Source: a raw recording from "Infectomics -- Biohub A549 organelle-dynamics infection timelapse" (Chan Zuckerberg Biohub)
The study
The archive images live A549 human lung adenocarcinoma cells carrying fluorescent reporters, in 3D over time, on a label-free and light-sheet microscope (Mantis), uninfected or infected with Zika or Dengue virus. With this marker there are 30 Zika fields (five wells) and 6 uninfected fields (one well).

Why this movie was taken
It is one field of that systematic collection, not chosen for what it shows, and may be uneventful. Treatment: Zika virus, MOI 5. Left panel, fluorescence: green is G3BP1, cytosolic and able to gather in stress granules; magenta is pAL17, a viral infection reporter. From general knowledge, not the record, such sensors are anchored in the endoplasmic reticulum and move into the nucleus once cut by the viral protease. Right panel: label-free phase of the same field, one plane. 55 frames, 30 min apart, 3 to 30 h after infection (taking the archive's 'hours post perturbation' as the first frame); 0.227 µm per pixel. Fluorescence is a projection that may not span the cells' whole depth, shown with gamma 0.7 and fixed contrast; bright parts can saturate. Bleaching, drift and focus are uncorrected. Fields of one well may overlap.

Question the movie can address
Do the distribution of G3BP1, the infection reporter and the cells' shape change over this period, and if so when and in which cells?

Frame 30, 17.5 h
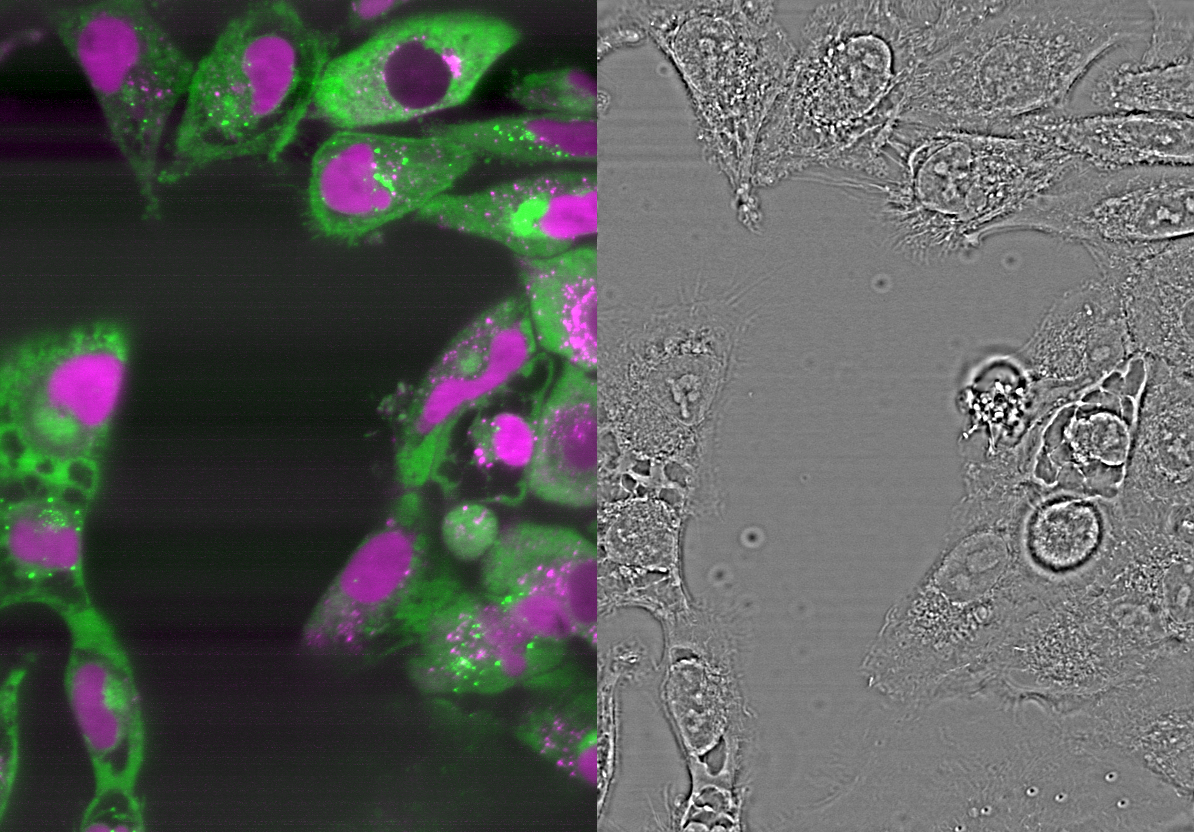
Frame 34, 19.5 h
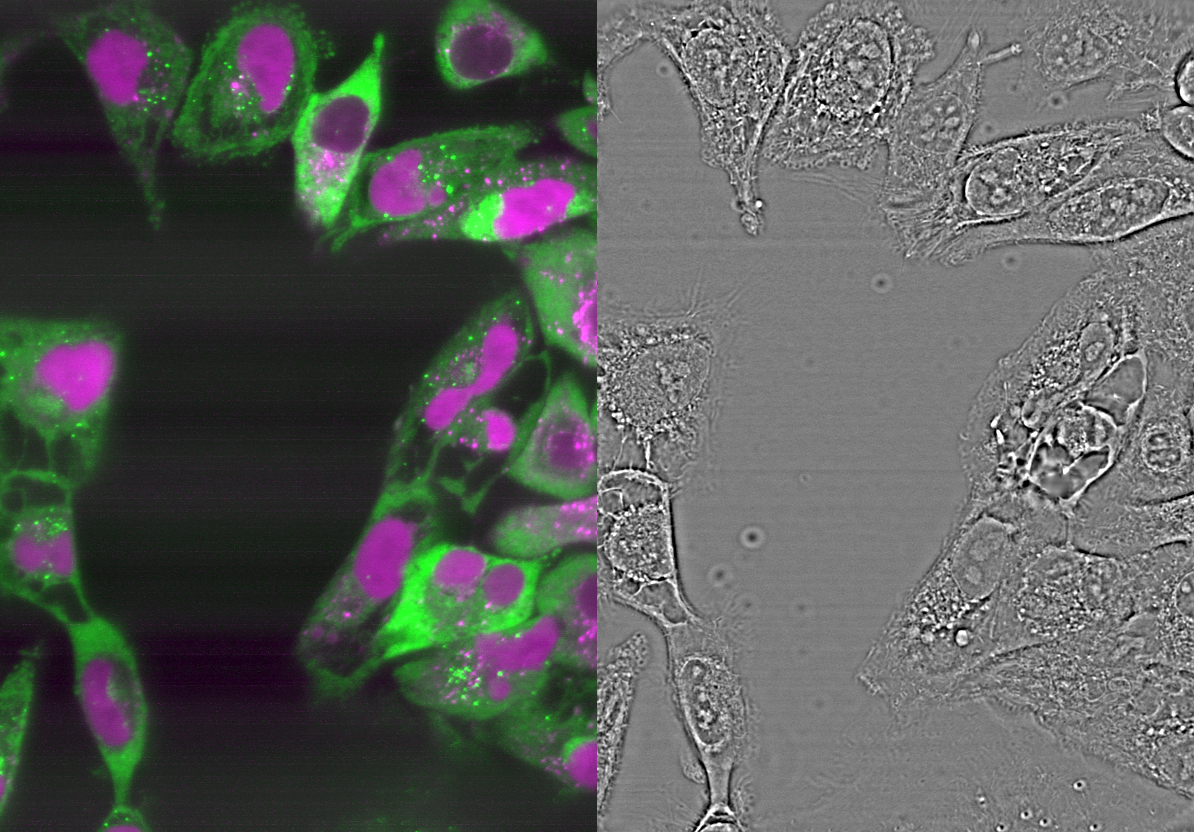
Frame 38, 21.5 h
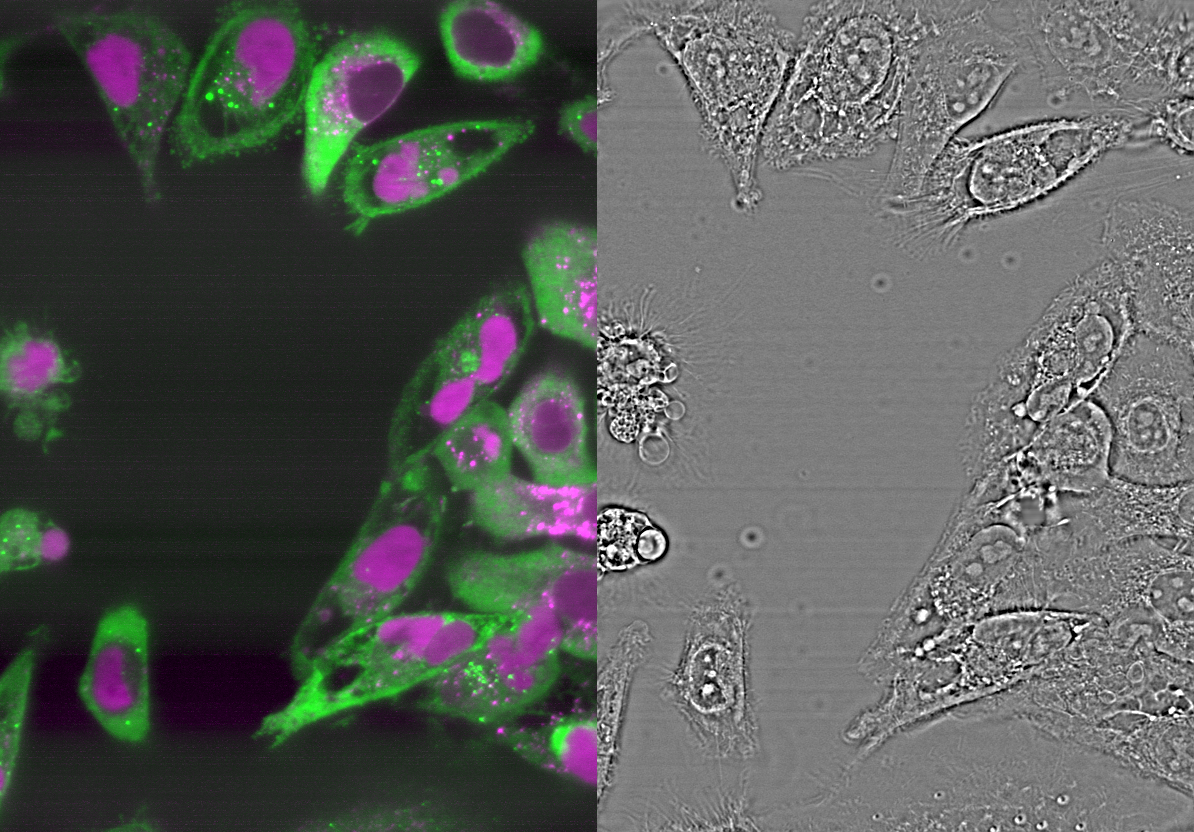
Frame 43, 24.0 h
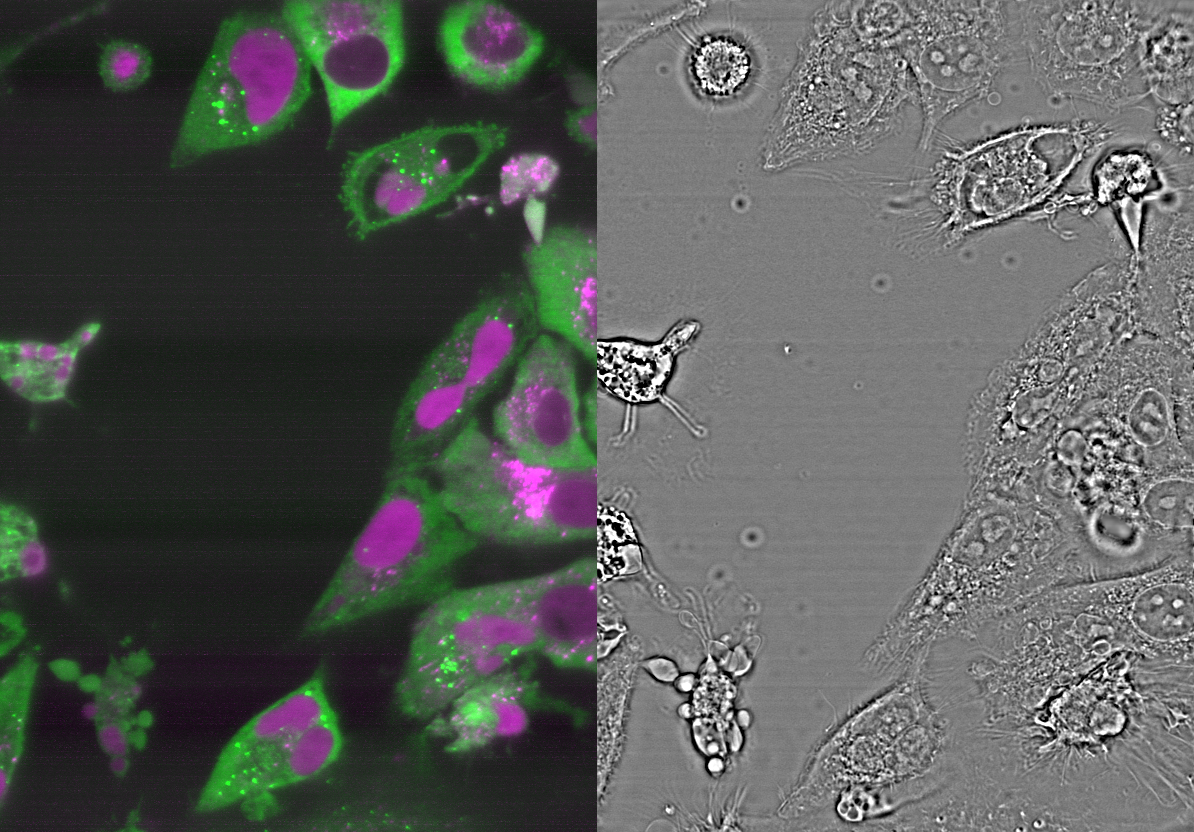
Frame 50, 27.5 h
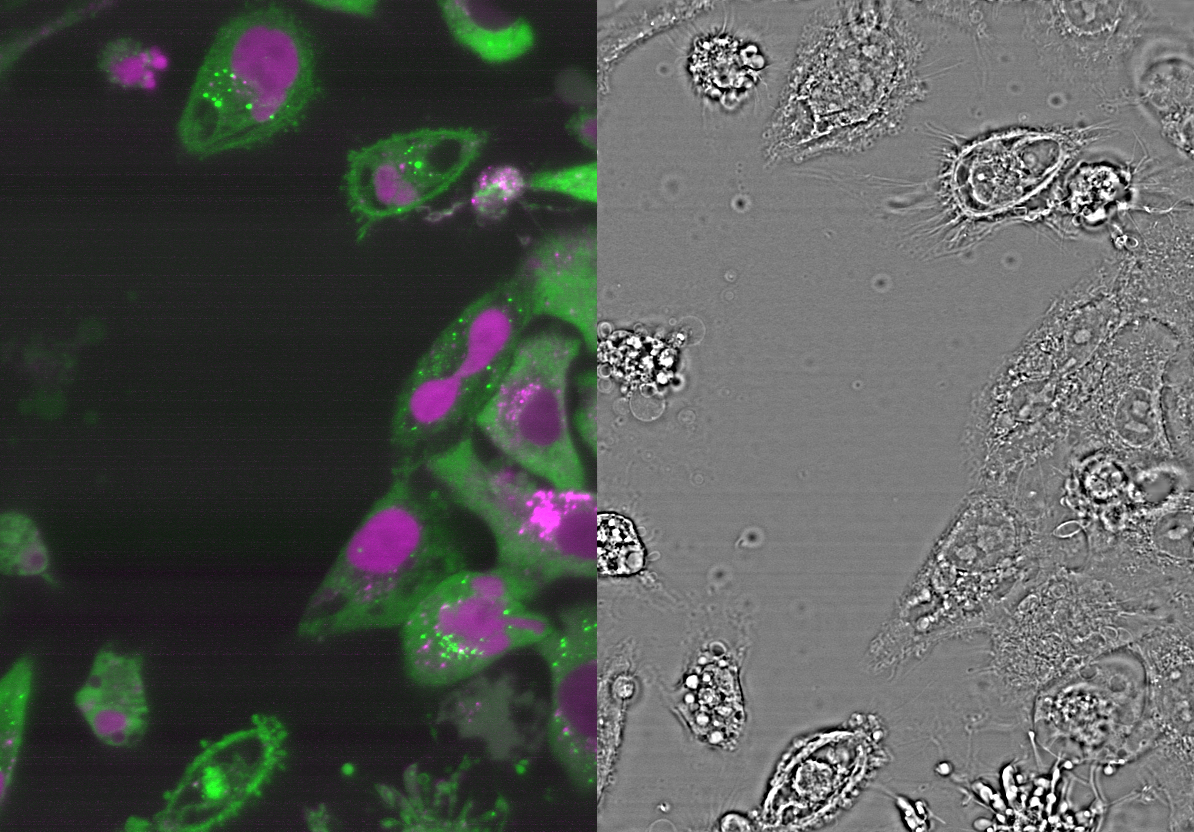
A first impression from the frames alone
One surviving cell repeatedly switches G3BP1 between a perinuclear patch and scattered granules. Frames: a diffuse G3BP1 patch lies beside the nucleus at 16-18 h, granules dominate near 19-19.5 h, the patch returns at 20.5-22 h, granules dominate at 22.5-23.5 h, the patch returns at 25-26 h, granules at 26.5-28 h, a fainter patch perhaps at 29 h, and granules at 30 h. That is three or more alternations in one cell, at intervals of a few hours, without death. Known: stress granules can oscillate in other virus infections, notably hepatitis C, through eIF2alpha phosphorylation and dephosphorylation. Inference: here G3BP1 may alternate between two destinations, a replication or organelle-associated pool and granules, instead of simply assembling and dissolving. The oscillating cell is also a long survivor, so cycling may mark tolerated infection.

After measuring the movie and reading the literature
Zika-infected cell repeatedly empties a G3BP1 depot
In one long-lived Zika-infected cell, the stress-granule protein G3BP1 builds up in a spot beside the nucleus and is abruptly lost from it four times while bright granules appear elsewhere; 7 of 10 such spots followed were lost abruptly and 5 of 10 rebuilt, but the matching granule burst was mostly missing in the other wells.

The first reader's observation holds in the cell named; its wider reading is weaker. No marker identifies the patch or the cause, the 3D stack was unavailable, and the link to granules mostly failed in other wells.

G3BP1 is a cytosolic RNA-binding protein that nucleates stress granules when translation stops. One Zika-infected cell, whose protease reporter is nuclear, keeps a G3BP1-rich zone beside its two-lobed nucleus from about 16 h. Its contrast falls from 1.81 to 0.31 between 22.0 and 22.5 h, from 1.48 to 0.16 between 26.0 and 26.5 h, and from 1.19 to zero between 29.0 and 29.5 h, after a shallower fall at 19-19.5 h. Bright granule signal elsewhere in the cell rises three- to twelvefold at 4 of 4 falls, then fades as the patch rebuilds. The inverse relation (rho -0.58, surrogate p 0.014) holds for bright granule signal, not for low-threshold counts, and the threshold was set after the first attempt. Patch loss and granule gain do not balance. Focus, neighbour brightness and saturation do not follow the patch. A projection that misses part of the cell could still exaggerate the losses, since whole-outline signal also falls; 30 min sampling hides the order of events.

Of 10 patch-bearing cells followed, selected because they showed a patch, 7 lost it abruptly, 5 rebuilt it and 2 rebuilt more than once: this cell and one in B6. Three never collapsed abruptly. Among six losses measured in B6 and D5, granules outside rose in two, stayed flat in two and fell in two. The one uninfected movie showed no patch. Recurrent loss and rebuilding is therefore seen in several cells; a switch between patch and granules is seen in one.

The best account, at about 45%, is inferred: episodes of translation arrest draw G3BP1 into granules, partly from a viral replication or membrane site. G3BP1 is known at Zika dsRNA sites, and stress granules occur in 10% of Zika-infected A549 cells. Independent responses, or breakup in place into the fine granules left at each minimum, fit the other wells as well or better. Cycling as a mark of tolerance is not supported: two cells that rebuilt their patch then died.

The nearest paper opened, PMC10830107, links G3BP1 condensation to disrupted replication organelles without showing repeated cycles in the passages read. Oscillating granules are known from a 2012 paper that I did not open. Photoconverting the patch while imaging the 3D stack every few minutes would test transfer; a p-eIF2alpha readout and PKR knockout would test the cause.

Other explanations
1. Two independent responses to one stress, without transfer (about 25%): the patch dissolves when translation stops while granules form from cytosol. Fits the poor link in other wells.
2. Breakup in place into fine granules, such as condensation at or disruption of a replication site (about 20%). For: fine granules stay in the zone at the minima in the main cell and after losses in B6 and D5, including losses without a burst outside.
3. Movement out of the projected depth (about 7%). Against: stable nuclear edge and neighbours, granules appear across the cell in the same frame. Not excluded: outline signal falls at three collapses.
4. RNase L-dependent bodies rather than stress granules: identity open; no marker.
5. Cycling marks tolerated infection: not supported. A main-field cell lost (frames 33-34) and regained (35-37) its patch and was dying by frame 38; the B5 cell regained its patch and died by about frame 45. The B6 and one D5 cell with rebuilding survived to the end. No test of survival was made.

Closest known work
Nearest opened: PMC10830107 (passages read): A549 with Zika or West Nile; 10% of Zika cells had stress granules, nearly all p-eIF2alpha positive; G3BP1-dependent RNA condensation correlates with disruption of replication organelles. Differs: no repeated cycle in one living cell in the passages read. 
PMC6613768 (passages read): G3BP1 co-localises with dsRNA and fractionates with Zika replication complexes in fixed Huh7 cells; no dynamics.
PMC13387004 (passages read): hepatitis C, G3BP1 lipid droplet rings and stress granules coexist; no repeated switching in the passages read.
PMC13497286 (passages read): live G3BP1 in coronavirus and alphavirus infection; granules form and dissolve.
PMC6513825 (review, passages read).
Not opened: PMC3873964 (Ruggieri 2012, oscillating translation and stress granules in virus infection; hepatitis C from general knowledge), the closest by title, and PMC5225315 (Roth 2017, flaviviruses and stress responses); both seen as references. PMC7008361 (abstract only): RNase L-dependent bodies.
Left as new, if those two do not show it: repeated loss and rebuilding of a perinuclear G3BP1 patch in living Zika-infected cells.

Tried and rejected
Not run: 3D stack, faster imaging, molecular markers, blind survey of all patch-bearing cells, more control movies. Low-threshold spot counts picked up cytoplasmic texture (overlay); absolute thresholds were chosen after that result, so the main correlation is exploratory. Field-wide bright spots: control 4-16 per frame in frames 20-55, Zika fields 42-261; but Zika fields already had 40-93 at frame 1 against 17 in the control, so this count is not specific to infection-induced granules. Reporter bleed-through: pAL17 puncta surround the patch rather than fill it. Common perturbation: two D5 cells and the B6 cell collapse at frame 30, the main cell does not; a field event in D5 is not excluded. Period: four bursts in one cell, not tested.

